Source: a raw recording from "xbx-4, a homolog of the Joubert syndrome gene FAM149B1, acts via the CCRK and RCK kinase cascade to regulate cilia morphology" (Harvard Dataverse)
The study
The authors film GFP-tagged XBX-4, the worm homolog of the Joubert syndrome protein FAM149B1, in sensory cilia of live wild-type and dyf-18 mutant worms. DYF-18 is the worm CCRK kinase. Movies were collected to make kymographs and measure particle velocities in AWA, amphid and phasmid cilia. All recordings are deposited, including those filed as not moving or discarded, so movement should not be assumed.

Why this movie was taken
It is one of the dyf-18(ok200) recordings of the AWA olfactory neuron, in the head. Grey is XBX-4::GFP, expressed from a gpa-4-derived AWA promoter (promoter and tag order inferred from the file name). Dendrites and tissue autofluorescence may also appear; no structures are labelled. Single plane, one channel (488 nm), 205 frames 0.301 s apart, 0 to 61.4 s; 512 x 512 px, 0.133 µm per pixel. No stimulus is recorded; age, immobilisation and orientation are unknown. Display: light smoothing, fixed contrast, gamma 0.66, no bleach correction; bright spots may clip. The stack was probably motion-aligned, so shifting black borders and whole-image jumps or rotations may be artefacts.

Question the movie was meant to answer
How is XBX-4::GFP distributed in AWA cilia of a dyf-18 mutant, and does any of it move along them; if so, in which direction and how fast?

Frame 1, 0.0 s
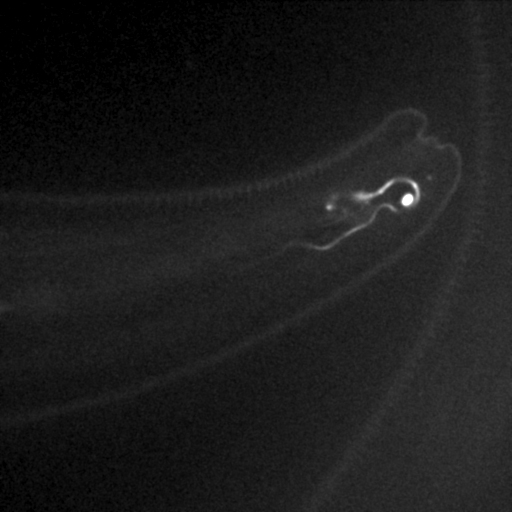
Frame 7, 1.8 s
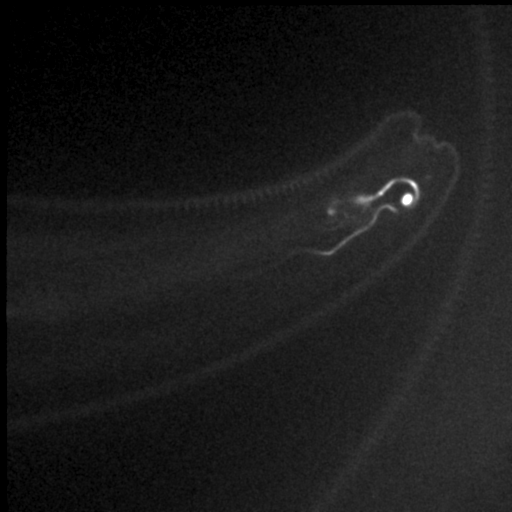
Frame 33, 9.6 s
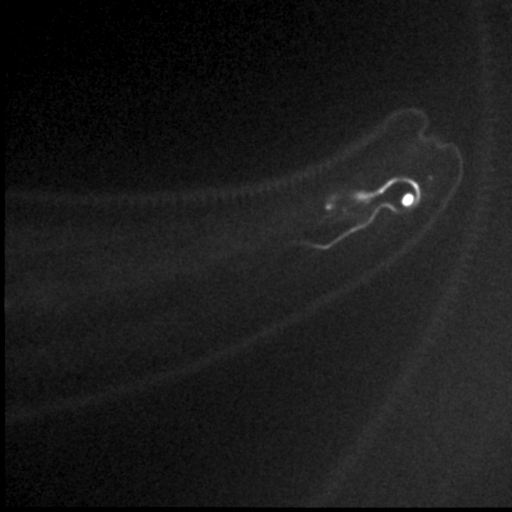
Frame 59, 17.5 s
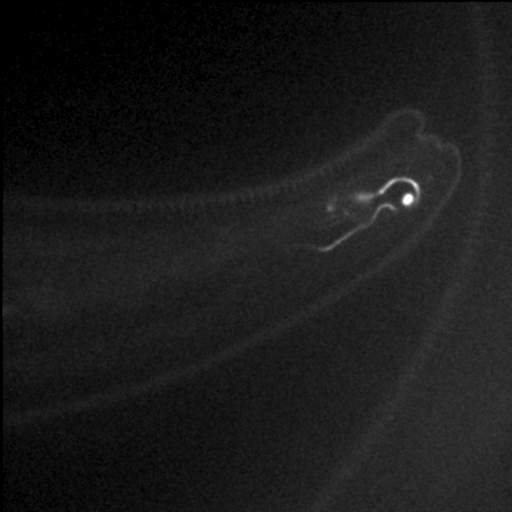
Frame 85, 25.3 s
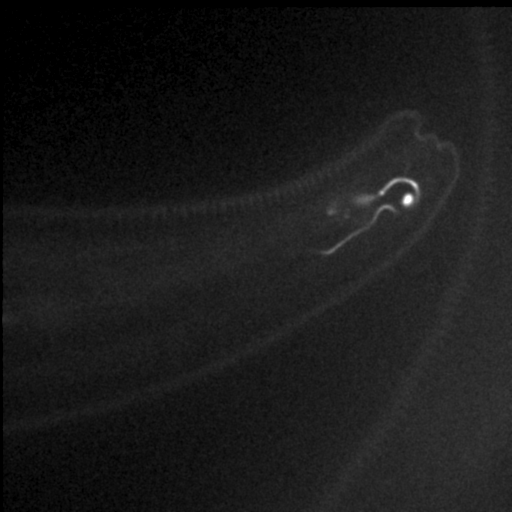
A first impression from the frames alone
XBX-4 traffic gets faster along the path: about 0.6, then 1, then 1.4 µm/s. Seen: the time-series notes give hook pulses of about 0.6 µm/s near the neck and nearer 1 µm/s by the pool. Trains then leave the thin process's front end, beside the pool, at about 1.4 µm/s. Known: in amphid channel cilia, trains run slowly where kinesin-II and OSM-3 work together and faster where OSM-3 acts alone. AWA is described as lacking clear segments, and MAK/CCRK pathway mutants are reported to disturb the sharing of work between the motors. Inference: hook, pool and thin process could be one long recurved cilium whose trains gradually shed kinesin-II, so a graded motor handover would survive without DYF-18. The last speed is at or above the usual OSM-3 range, so dynein in a separate process is a real alternative. Hook speeds are only moderately reliable.

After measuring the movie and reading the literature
Ciliary cargo speeds up along one mutant cilium
In one mutant worm, a ciliary protein moves outward at about 0.5 µm/s near the cilium's base and 0.9 µm/s a few micrometres on, while a thin strand nearby carries it at 1.2 to 1.5 µm/s; the strand was not shown to be the same cilium, and the only other mutant cilium that could be measured showed no speed-up.

What cannot be claimed comes first. No motor was imaged, no z-stack or base marker exists, wild type lacked contrast, and acceleration was seen in 1 of 2 dyf-18 cilia in which proximal traffic could be measured.

Cilia are built by protein trains hauled outward by two kinesins. In rod-like C. elegans cilia slower kinesin-II works near the base and faster OSM-3 takes over, so trains speed up. The first reader proposed that XBX-4 does this in a dyf-18 AWA cilium at 0.6, then 1, then 1.4 µm/s.

The speeds are real in this animal. After local re-registration and ridge-following, hook traffic runs outward at 0.5 µm/s near the base, rising to 0.9 at 4.4 µm. The rise appears in 3 of 3 time blocks, weakly in the last, vanishes on time shuffling, and constant-speed synthetic trains read back flat. Less corrected analyses gave 0.3-0.6 without a clear rise, because a stationary signal pulls them down. The thin process carries trains one way, front to rear, at 1.2 rising to about 1.5 µm/s.

The raw data are one optical plane, lightly smoothed and probably motion-aligned. Foreshortening is unlikely because the accelerating stretch stays in focus together; alignment would not create a reproducible gradient of slopes.

The step between the structures is the weak point. The last 4 µm of hook lie beside a saturated pool and are unreadable. The hook curls toward the process with a faint bridge that may be blur. Train matching was uninformative, its hook control failing. One cilium or two structures are about equally likely.

Other animals do not support a rule: the full gradient repeats in 0 of 5. In dyf-18_027 trains keep a constant 0.32-0.40 µm/s over 16 µm. In dyf-18_017 a thin process carries trains rearward at about 2 µm/s, slowing to 1.5. Thin processes in dyf-18_032 and dyf-18_027 show no resolved motion. Rearward traffic argues against dendritic dynein, since amphid dendrites are mostly minus-end-out (established knowledge).

In print, graded acceleration through motor exchange is known in wild-type phasmid cilia (PMC11043347), and AWA cilia are described as lacking clear segments (PMC9391949). The source paper could not be opened; the record describes particle velocities but no position profile.

Conclusion: observation confirmed; mechanism and path continuity undecided. What is left as new is modest: one accelerating hook in a new neuron and genotype, and a sibling cilium that does not accelerate. KAP-1 and OSM-3 imaging with a base marker and z-stacks would settle it.

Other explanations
1. Thin process is a different structure (other AWA's cilium, ectopic branch from the ciliary base or dendritic branch), so the 0.9-to-1.2 step joins two unrelated tracks: about 45%, overlapping with 2 and 3. For: the gap, dyf-18_017's separate process, ectopic AWA periciliary branches after IFT loss, dendritic branches annotated in AWA images. Against: the geometry around the pool.
2. Dynein in a dendrite-like process: about 10%. Speed is compatible. Against: established knowledge that amphid dendrites are mostly minus-end-out, so dynein would carry cargo toward the nose, whereas this traffic runs rearward.
3. Retrograde IFT in a cilium whose tip lies at the pool: about 10%. Compatible with 1.3-1.5 µm/s, but no opposite traffic was detected, whereas anterograde trains usually dominate.
4. Projection effect, hook tilting out of the single plane: about 7%. A rise from 0.5 to 0.9 would need a start tilt above 50 degrees and several micrometres of depth, yet the hook's first 5 µm stay in focus together in good frames.
5. Processing artefact (alignment, smoothing, my shape correction): about 5%. Shuffle null and injections argue against; the dependence on correction for the stationary signal is the reason it is not lower.
6. Transition-zone crowding rather than motor exchange as a cause of slow hook speed: about 30% as contributor; not separable here.

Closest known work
Nearest opened: PMC11043347 (passages): in wild-type phasmid cilia, trains are slow across the transition zone and accelerate as OSM-3 gradually replaces kinesin-II. Same: graded outward acceleration. Differs: PHA/PHB, single motors labelled, wild type, proximal few micrometres; here AWA, dyf-18, XBX-4. Left as new: one example of proximal acceleration of XBX-4 in a dyf-18 AWA cilium, and a sibling cilium without it.
PMC9391949 (opened): AWA cilia lack clearly marked middle and distal segments; DYF-18 acts upstream of DYF-5 on AWA cilium shape; dendritic branches annotated. No transport speeds.
PMC11593760 (passages): ectopic branches from the AWA periciliary region on IFT loss; a rival identity for the thin process.
PMC11217292 (passages): summary of the kinesin-II to OSM-3 handover, DYF-5 and OSM-3; aberrant neurites with hyperactive OSM-3; no dyf-18 AWA speeds found.
PMC3555962 (abstract only): slow middle and faster distal segments, and mutants that separate the motors.
PMC13126320 (passages): xbx-4 behaviour, no transport.
Maurya 2019, cited in PMC9391949 for dyf-18/dyf-5, was not found in the collection; PMC12020746 and PMC2063699 could not be opened.

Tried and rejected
First-pass hook speeds of 0.3-0.6 µm/s were pulled toward zero by whole-hook focus and brightness changes; corrected by removing per-frame smooth shape changes and masking 26 bad frames. The same gradient came out without the mask. Hook speeds beside the pool by off-axis sampling: failed. Matching trains from hook to process: uninformative; within-hook controls failed (1.5 to 3 µm gave the wrong sign of lag, r 0.24 against null 0.23; 1.5 to 4.5 µm below null). Within the process the match was borderline over 4 µm (2.7 s, r 0.20 at null 0.20) and above null over 7 µm (5.4 s, 0.24 against 0.16), both giving 1.3-1.5 µm/s. Wild-type profile: insufficient contrast. Two scripts failed in part on technical errors and were rerun.

